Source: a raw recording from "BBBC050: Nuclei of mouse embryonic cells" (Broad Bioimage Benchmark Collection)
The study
15 live early mouse embryos were filmed in 3D fluorescence, from the fertilized egg towards the blastocyst, and published as a benchmark for segmenting nuclei. Eleven carry H2B-mRFP1 (IX71 microscope) and four H2B-mCherry (CV1000); "train" and "test" name these two sets, not treatments.

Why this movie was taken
It is one of the four H2B-mCherry embryos, not chosen for what it shows; no treatment or stimulus is recorded. Grey is histone H2B-mCherry, which marks chromatin, including that of any polar bodies; cell outlines are not labelled. Single panel, 20x oil lens, field 90 x 91 µm, 0.2 µm per pixel (0.8 µm raw, enlarged 4x). Each frame is a maximum projection of 51 planes 2.0 µm apart, so nuclei at different depths can overlap. There are 11 frames, 8 h 20 min apart, from 0 to 83 h 20 min after imaging began; times are inferred from file names and the stated 10 min interval. Only every 50th stack is archived, so divisions and movements can fall between frames and single nuclei cannot be tracked reliably. Time since fertilization is unknown. Light smoothing, fixed contrast with gamma 0.55 (brightest spots clip); no registration or bleaching correction.

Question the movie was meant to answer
How do the number, size, brightness, shape and arrangement of the labelled chromatin objects compare from frame to frame?

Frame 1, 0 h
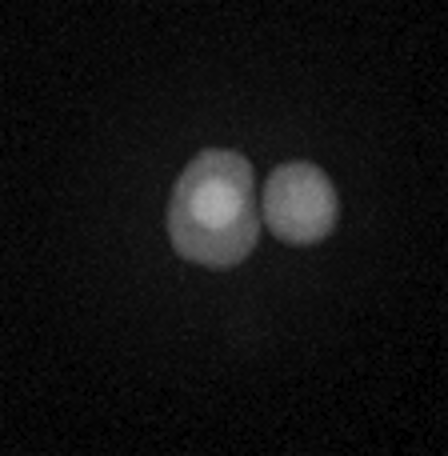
The system is a live mouse embryo at the start of preimplantation development, when an egg about 70-80 µm wide divides without growing. Maternal and paternal genomes are first packaged in separate pronuclei, which replicate their DNA, move together, and lose their envelopes so that the chromosomes share the first mitotic spindle. Cleavage then yields progressively smaller cells that compact, and the outer ones become trophectoderm around an inner cell mass. H2B-mCherry, carried in nucleosomes, lets the movie sample how chromatin is divided among more nuclei over about 83 h.

The embryo is probably a late one-cell zygote in interphase. Two unequal nuclei, roughly 19 by 25 µm and 15 by 17 µm, lie almost touching near the center of the field, as apposed pronuclei do; the nuclei of a two-cell embryo are usually more alike and farther apart. The larger is probably paternal, as is typical in mouse, but H2B cannot show parentage. Their smooth outlines and diffuse signal indicate decondensed chromatin, with no mitotic chromosomes. The bright disc, about 10 µm wide, in the larger nucleus is probably a nucleolus precursor body holding tagged histone. Several small precursor bodies fuse into a single large one in mouse zygotes (PMC6101414), overexpressed H2B is held in nucleoli of cultured human cells (PMC6165600), and the three other zygotes of this set carry similar discs inside their pronuclei. A polar body is far too dim to make it: the only candidate here is a barely visible patch about 14 µm outside the pronuclei.

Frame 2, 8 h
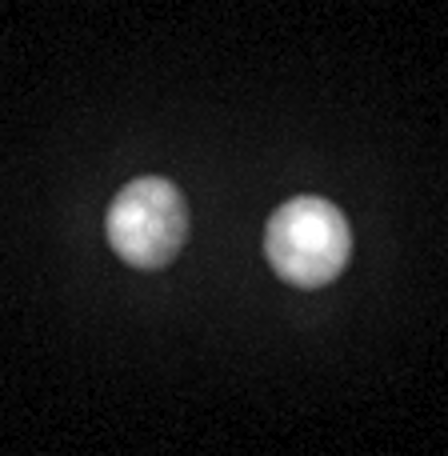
The embryo has probably completed its first cleavage and is now in interphase of the two-cell stage. The unequal, nearly touching nuclei have given way to two well-matched ones, each about 17 by 19 µm and about 32 µm apart center to center, as expected if mitosis united the parental chromosomes on one spindle and gave each blastomere a diploid set. Pronuclei normally converge rather than separate and equalize, which supports the zygote reading at 0 h, although the division itself fell between frames.

Both nuclei are much brighter than the pronuclei while their total volume has changed little, so tagged histone has probably kept accumulating through continued synthesis and fluorophore maturation, beyond any effect of packing. Their texture is also less even: one carries several bright rounded patches, the other a large clipped one. Nucleolus precursor bodies holding tagged histone, or condensed chromatin around them, would explain these in both nuclei, as they would the disc in the pronucleus.

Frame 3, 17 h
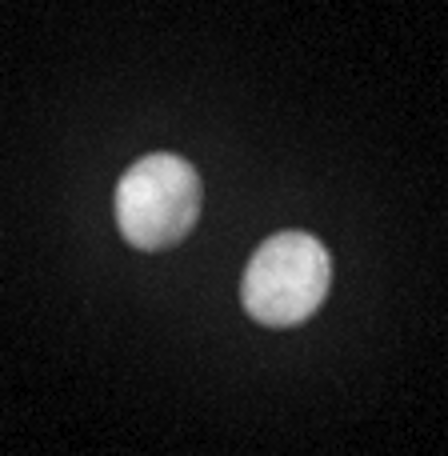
The embryo is still in interphase of the two-cell stage, with two smooth, matched nuclei and no condensed chromosomes. A second cleavage is unlikely to have gone unseen, since it would normally leave four nuclei. Remaining at two cells for over 8 h fits this stage, which in mouse typically lasts about 20 h and has a long G2 in which the major wave of zygotic transcription occurs; H2B reports neither directly.

Each nucleus has grown modestly, to about 18 by 20 µm, as expected from continued protein import. The large clipped patch has gone from one nucleus, leaving finely mottled chromatin, while the other keeps a softer bright region. Tagged histone may have redistributed as nucleolus precursor bodies remodeled; in mouse they give way to functional nucleoli around the late two-cell stage (PMC11065130). No separate polar body can be made out, though a dim one could lie hidden behind a nucleus.

The nuclei are still about 30 µm apart, but the line joining them has turned roughly 24° in projection, probably because the embryo rotated or the nuclei shifted within their blastomeres.

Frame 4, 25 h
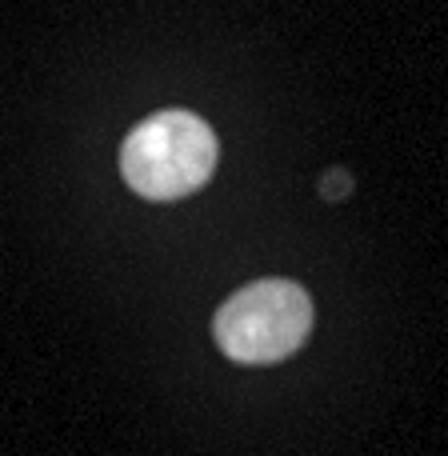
The embryo probably remains at the two-cell stage, now for at least about 17 h, and is likely late in that cycle. Its two large nuclei, about 20 by 19 and 20 by 17 µm, have smooth outlines and no mitotic chromosomes, so entry into the second cleavage is not yet visible. One contains a sharper, two-lobed clipped patch and the other smaller bright spots, probably local chromatin compaction or remodeled nucleolar regions.

A third, much dimmer body about 7-8 µm across, with a slightly brighter rim, now lies apart from both nuclei. It is probably polar body chromatin, though a cell fragment is possible; its small size and faintness argue against a third blastomere. Being so faint, it cannot itself produce the clipped patch in a maximum projection.

The nuclei now lie about 38 µm apart, and their axis has turned another 30° or so, suggesting that the embryo rotated or its blastomeres shifted.

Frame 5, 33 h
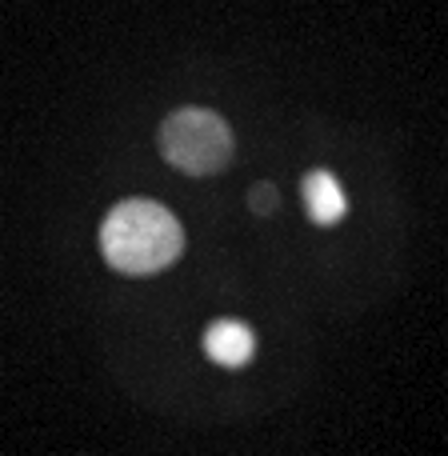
The embryo has probably completed its second cleavage and reached four cells, its blastomeres dividing out of step. The two large nuclei have been replaced by four chromatin masses of two kinds, each probably a sister pair. Two are decondensed interphase nuclei, about 15 and 17 µm across, so their mother divided first. The others are compact, clipped and nearly textureless, about 10 and 9 by 12 µm, as expected just after mitosis, before chromatin decondenses and import re-expands the nuclei. In other fertilized mouse embryos the three-cell stage lasts about 1 h (median, PMC3329427), so the lag need not be long.

The compact masses lie about 35 µm apart, each within its own faint, cell-sized glow roughly 40-50 µm wide that ends at a rounded outer border. This is probably unbound histone released when the envelope broke down and not yet reimported: in another zygote of this set the whole cytoplasm glows in the same way around condensed chromosomes. Two such domains suggest the sisters already occupy separate blastomeres. Entry of this pair into a third mitosis would be early, since the embryo still had two nuclei at 25 h. Such asynchrony is normal in mouse.

One large nucleus is dimmer than its presumed sister, perhaps because it lies deeper. The faint 7 µm body persists undivided, supporting polar body chromatin.

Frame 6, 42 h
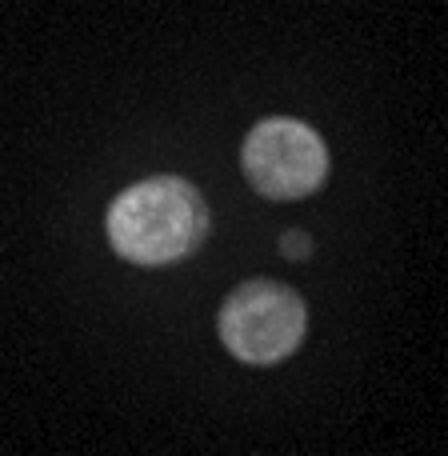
The embryo is now probably at four cells, with all its blastomeres in interphase. Three smooth outlines are visible, but the widest, about 21 by 18 µm, contains a sharp inner arc with a dimmer crescent beyond it, as two nuclei overlapping at different depths would produce. Four blastomeres often pack as a tetrahedron, which makes such overlap likely.

No compact masses remain. If the pair at 33 h had just left mitosis, its chromatin has decondensed and nuclear import has swollen each nucleus from about 10 to 17-18 µm, roughly a fivefold gain in volume. Dilution of tagged histone through that volume would explain the lost clipping, and the cytoplasmic glow has faded, as expected if free histone was reimported. Finding four nuclei rather than six weakens the alternative of a third mitosis at 33 h, although a dim crescent on another nucleus means a hidden fifth cannot be excluded.

Mottled chromatin with darker areas, perhaps nucleoli, also fits interphase. The faint 7 µm body persists undivided, as a polar body would.

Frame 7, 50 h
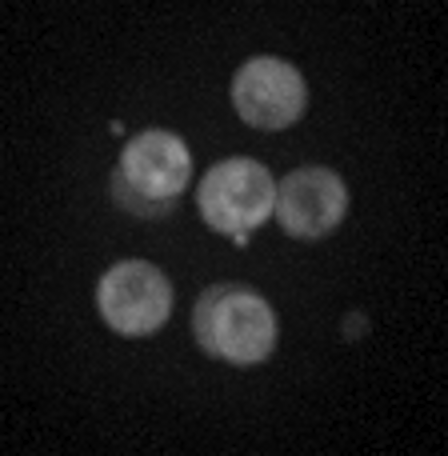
The embryo has probably completed its third cleavage, all four blastomeres dividing within about 8 h to give eight interphase cells. Six bright nuclei are visible, and dim crescents behind two of them fit two deeper nuclei. Doubling to eight supports the four-cell reading at 42 h.

The nuclei now measure about 14-15 µm, down from 16-18 µm. Each holds roughly 65% of its former volume rather than half, so total nuclear volume has risen by about a third while the cytoplasm is only being partitioned. Nuclei therefore take up a growing share of the cell as cleavage proceeds, probably because import and envelope supply do not limit them in strict proportion to cell volume. Rounded darker areas within several are probably nucleoli. Compaction normally begins at this stage, but H2B cannot show it.

Two new bodies about 3 µm across, one touching a nucleus and one close to another, are probably micronuclei formed from chromosomes that lagged or misaligned in mitosis, a common error in mouse cleavage (66 of 231 imaged embryos formed them by the third mitosis; PMC6972754); chromatin fragments remain possible. The faint undivided body, probably the polar body, is dimmer and slightly smaller, perhaps degenerating, and now lies outside the nuclear cluster.

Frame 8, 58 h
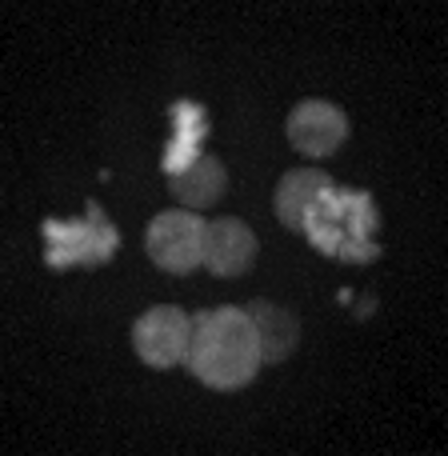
The embryo is caught midway through its fourth cleavage, going from eight cells toward sixteen, with blastomeres dividing out of step. Three cells are in mitosis, their H2B concentrated in condensed chromosomes. One has a bar about 15 by 6 µm, a metaphase plate seen edge-on. Another has a knotted ring about 15 µm across, either prometaphase chromosomes around the spindle or a plate seen along its axis. The third is a broad jagged mass, probably prometaphase or a tilted plate, whose dim projection could be an unaligned chromosome arm.

Eight interphase nuclei are visible, plus a possible hidden ninth. Most are about 12 µm across, roughly 55-60% of the volume at 50 h, as expected of new daughters; one of about 14 by 16 µm probably belongs to an undivided cell. Four divided cells, three dividing and one waiting would give twelve, consistent with eight at 50 h.

Two roughly 3 µm bodies remain, neither clearly beside a nucleus, so unincorporated micronuclei or chromatin fragments are both possible. The presumed polar body has shrunk to about 5 µm, supporting degeneration.

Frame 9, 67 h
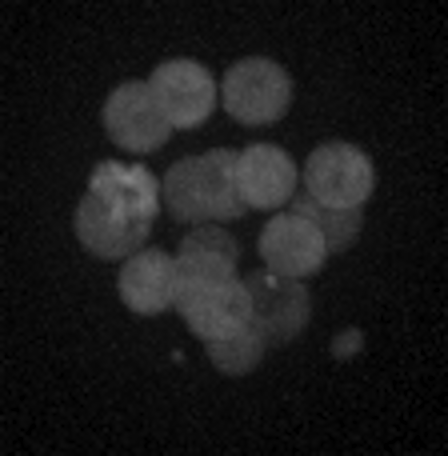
The embryo has probably completed its fourth cleavage and is now a morula of about sixteen cells. About sixteen or seventeen nuclei can be made out, although overlap leaves the count uncertain, and the three condensed chromosome sets of 58 h are gone, presumably divided into interphase daughters.

One cell seems to be entering mitosis: its brighter chromatin forms coarse strands around a dark gap, with a notched outline, fitting prophase or early prometaphase. A nucleus reforming after mitosis would normally have a similar sister, and none is evident. With about sixteen nuclei present, this is probably an early fifth cleavage, though a late fourth cannot be excluded.

Most nuclei are 12-13.5 µm across, slightly larger than the new daughters at 58 h, as expected from continued import. Their lower brightness could reflect histone dilution or bleaching.

The presumed polar body is about 4 by 6 µm and brighter than at 58 h, but still holds only about half the signal it had at four cells, so gradual degeneration remains plausible, with depth adding some variation. A 3 µm body that lay beside it at 58 h may now overlap it. Two roughly 3 µm bodies persist; one lies outside the nuclear cluster, favoring a chromatin fragment.

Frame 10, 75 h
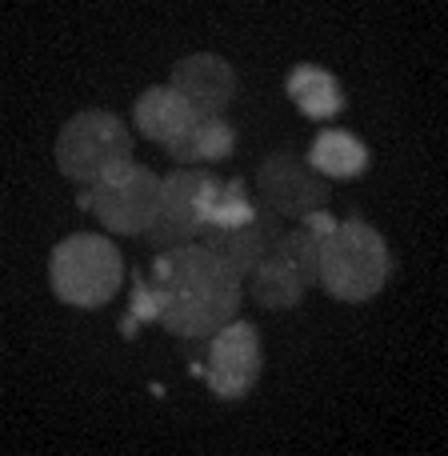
The embryo has entered an incomplete, uneven fifth cleavage, with signs that some cells are losing nuclear integrity. Two bright, compact nuclei about 10-11 µm across, lying 13 µm apart, could be newly separated sisters still decondensing, or a pair of condensed, arrested nuclei; one frame cannot decide. A ragged mass about 12 µm wide, with projecting lobes, is probably prometaphase chromatin with unaligned chromosomes, though a collapsing nucleus is possible.

I can separate only about 15-20 nuclei or chromosome sets, short of thirty-two, although overlap hides some. Several interphase nuclei have swollen to 14-17 µm and dimmed, suggesting a prolonged cycle with continued import; flattening, or extra genome copies after failed division, could also enlarge them.

Small chromatin bodies have risen from about three to at least seven, including an irregular cluster beside one large nucleus. Some are bright and 5-7 µm across, larger than typical micronuclei, as shrunken nuclei or pieces of dying cells would be. Chromosome missegregation or apoptotic fragmentation would explain them; H2B alone cannot decide. The presumed polar body can no longer be told apart from these. No clear nucleus-free cavity shows a blastocoel.

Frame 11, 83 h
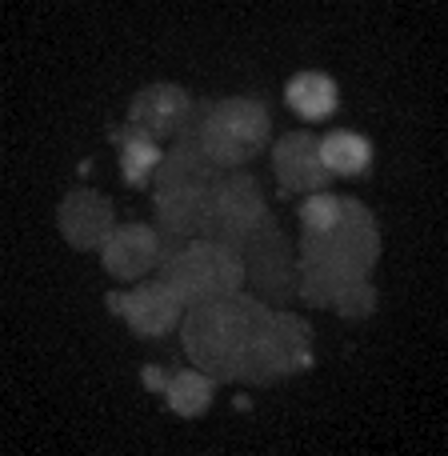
The embryo appears to have slowed or stalled rather than finished a fifth cleavage. I can separate only about 17-21 nuclei, with overlap hiding some. In other work 71 of 97 cultured mouse embryos had cavitated by 96 h after insemination (PMC10978378), an age this embryo has probably about reached. The nuclear cluster has not widened and no clear blastocoel shows, although a projection could mask a cavity. The other embryos of this set also show condensed bodies or fragments at this age and no unmistakable cavity, so culture, imaging or the label may contribute.

The deeper nuclei have become so dim and crowded that their outlines merge. Two large, dim masses, about 20 by 28 and 23 by 32 µm, are probably overlapping nuclei; enlarged or flattened nuclei are also possible. Division may continue locally: where a 14-15 µm nucleus sat at 75 h, two of about 11-12 µm now lie side by side, similar in combined volume, though they cannot be tracked. The central ragged mass is gone, its outcome unseen.

The bright pair at the cluster's edge, probably the same cells, remains about 10 µm across and 13 µm apart. New daughters should have swollen and dimmed within 8 h, so arrested or excluded cells are likelier.

A new bright, wedge-shaped mass could be mitotic or pyknotic chromatin. About six small bodies persist, consistent with missegregation or apoptosis.

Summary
A mouse embryo cleaves without growing, sharing its egg cytoplasm among smaller cells and nuclei. This one probably began as a late zygote with two unequal, apposed pronuclei (0 h). By 8 h it had two matched, separated nuclei, and it stayed at two cells through 25 h, when maternal products normally give way to zygotic transcription, which H2B does not report. Its second cleavage was out of step: at 33 h two large nuclei accompanied two compact ones, each in its own cell-sized glow of probably unbound histone. It was probably at four interphase cells by 42 h and eight by 50 h. At 58 h three cells were in mitosis among at least eight interphase nuclei, and by 67 h the embryo had about sixteen. The fifth cleavage then faltered. Nuclei became uneven in size and brightness, small chromatin bodies multiplied, and only about 17-21 nuclei could be separated at 83 h, with no clear blastocoel. The embryo had probably slowed or stalled, although overlap may hide both nuclei and a cavity, and the other three embryos of the set also show condensed or fragmented chromatin at this age.

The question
The movie answers partly. Number is clear at two (0-25 h) and four (33 h), inferred through overlap at four (42 h) and eight (50 h), and approximate from 58 h. Typical interphase nuclei shrank from 17-20 µm at two cells to 16-18, 14-15 and 12-13.5 µm at four, eight and about sixteen, then ranged widely. Brightness rose after 0 h and later fell, but projection, clipping and possible bleaching prevent histone measurement. Smooth interphase outlines dominate; 58 h shows condensed chromosomes most clearly, and 75-83 h show irregular masses and fragments. Arrangement went from an apposed pair through separated nuclei to a crowded cluster.

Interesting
1. Small chromatin bodies appeared by 50 h, before cleavage faltered, and were more numerous at 75-83 h. Early missegregation may have compromised later cells: in other mouse embryos, micronuclei formed by the third mitosis lowered the blastocyst rate to 35 of 66, against 55 of 57 after normal segregation (PMC6972754). The bodies' presence is fairly certain, their cause is not. The intervening 10 min stacks, if available, could reveal lagging chromosomes; centromere, lamin and cleaved-caspase staining would separate micronuclei from apoptotic fragments.

2. Two compact, bright nuclei at the cluster's edge look alike at 75 and 83 h. They may belong to arrested or excluded cells; confidence is moderate because they cannot be tracked. Continuous tracking, a membrane label and EdU would show whether they remain integrated and replicate DNA.

3. Total nuclear volume, estimated from diameters, rose at each cleavage, by roughly half from two to four cells, a third to eight and about half again at sixteen, or about threefold in all. Nuclei thus claimed a growing share of a fixed cytoplasm, so import or envelope supply probably does not scale simply with cell volume. Confidence in the steady rise is moderate and in each step low, given cell-cycle differences and projection; 3D segmentation at matched phases, with membrane and lamin labels, would test it.

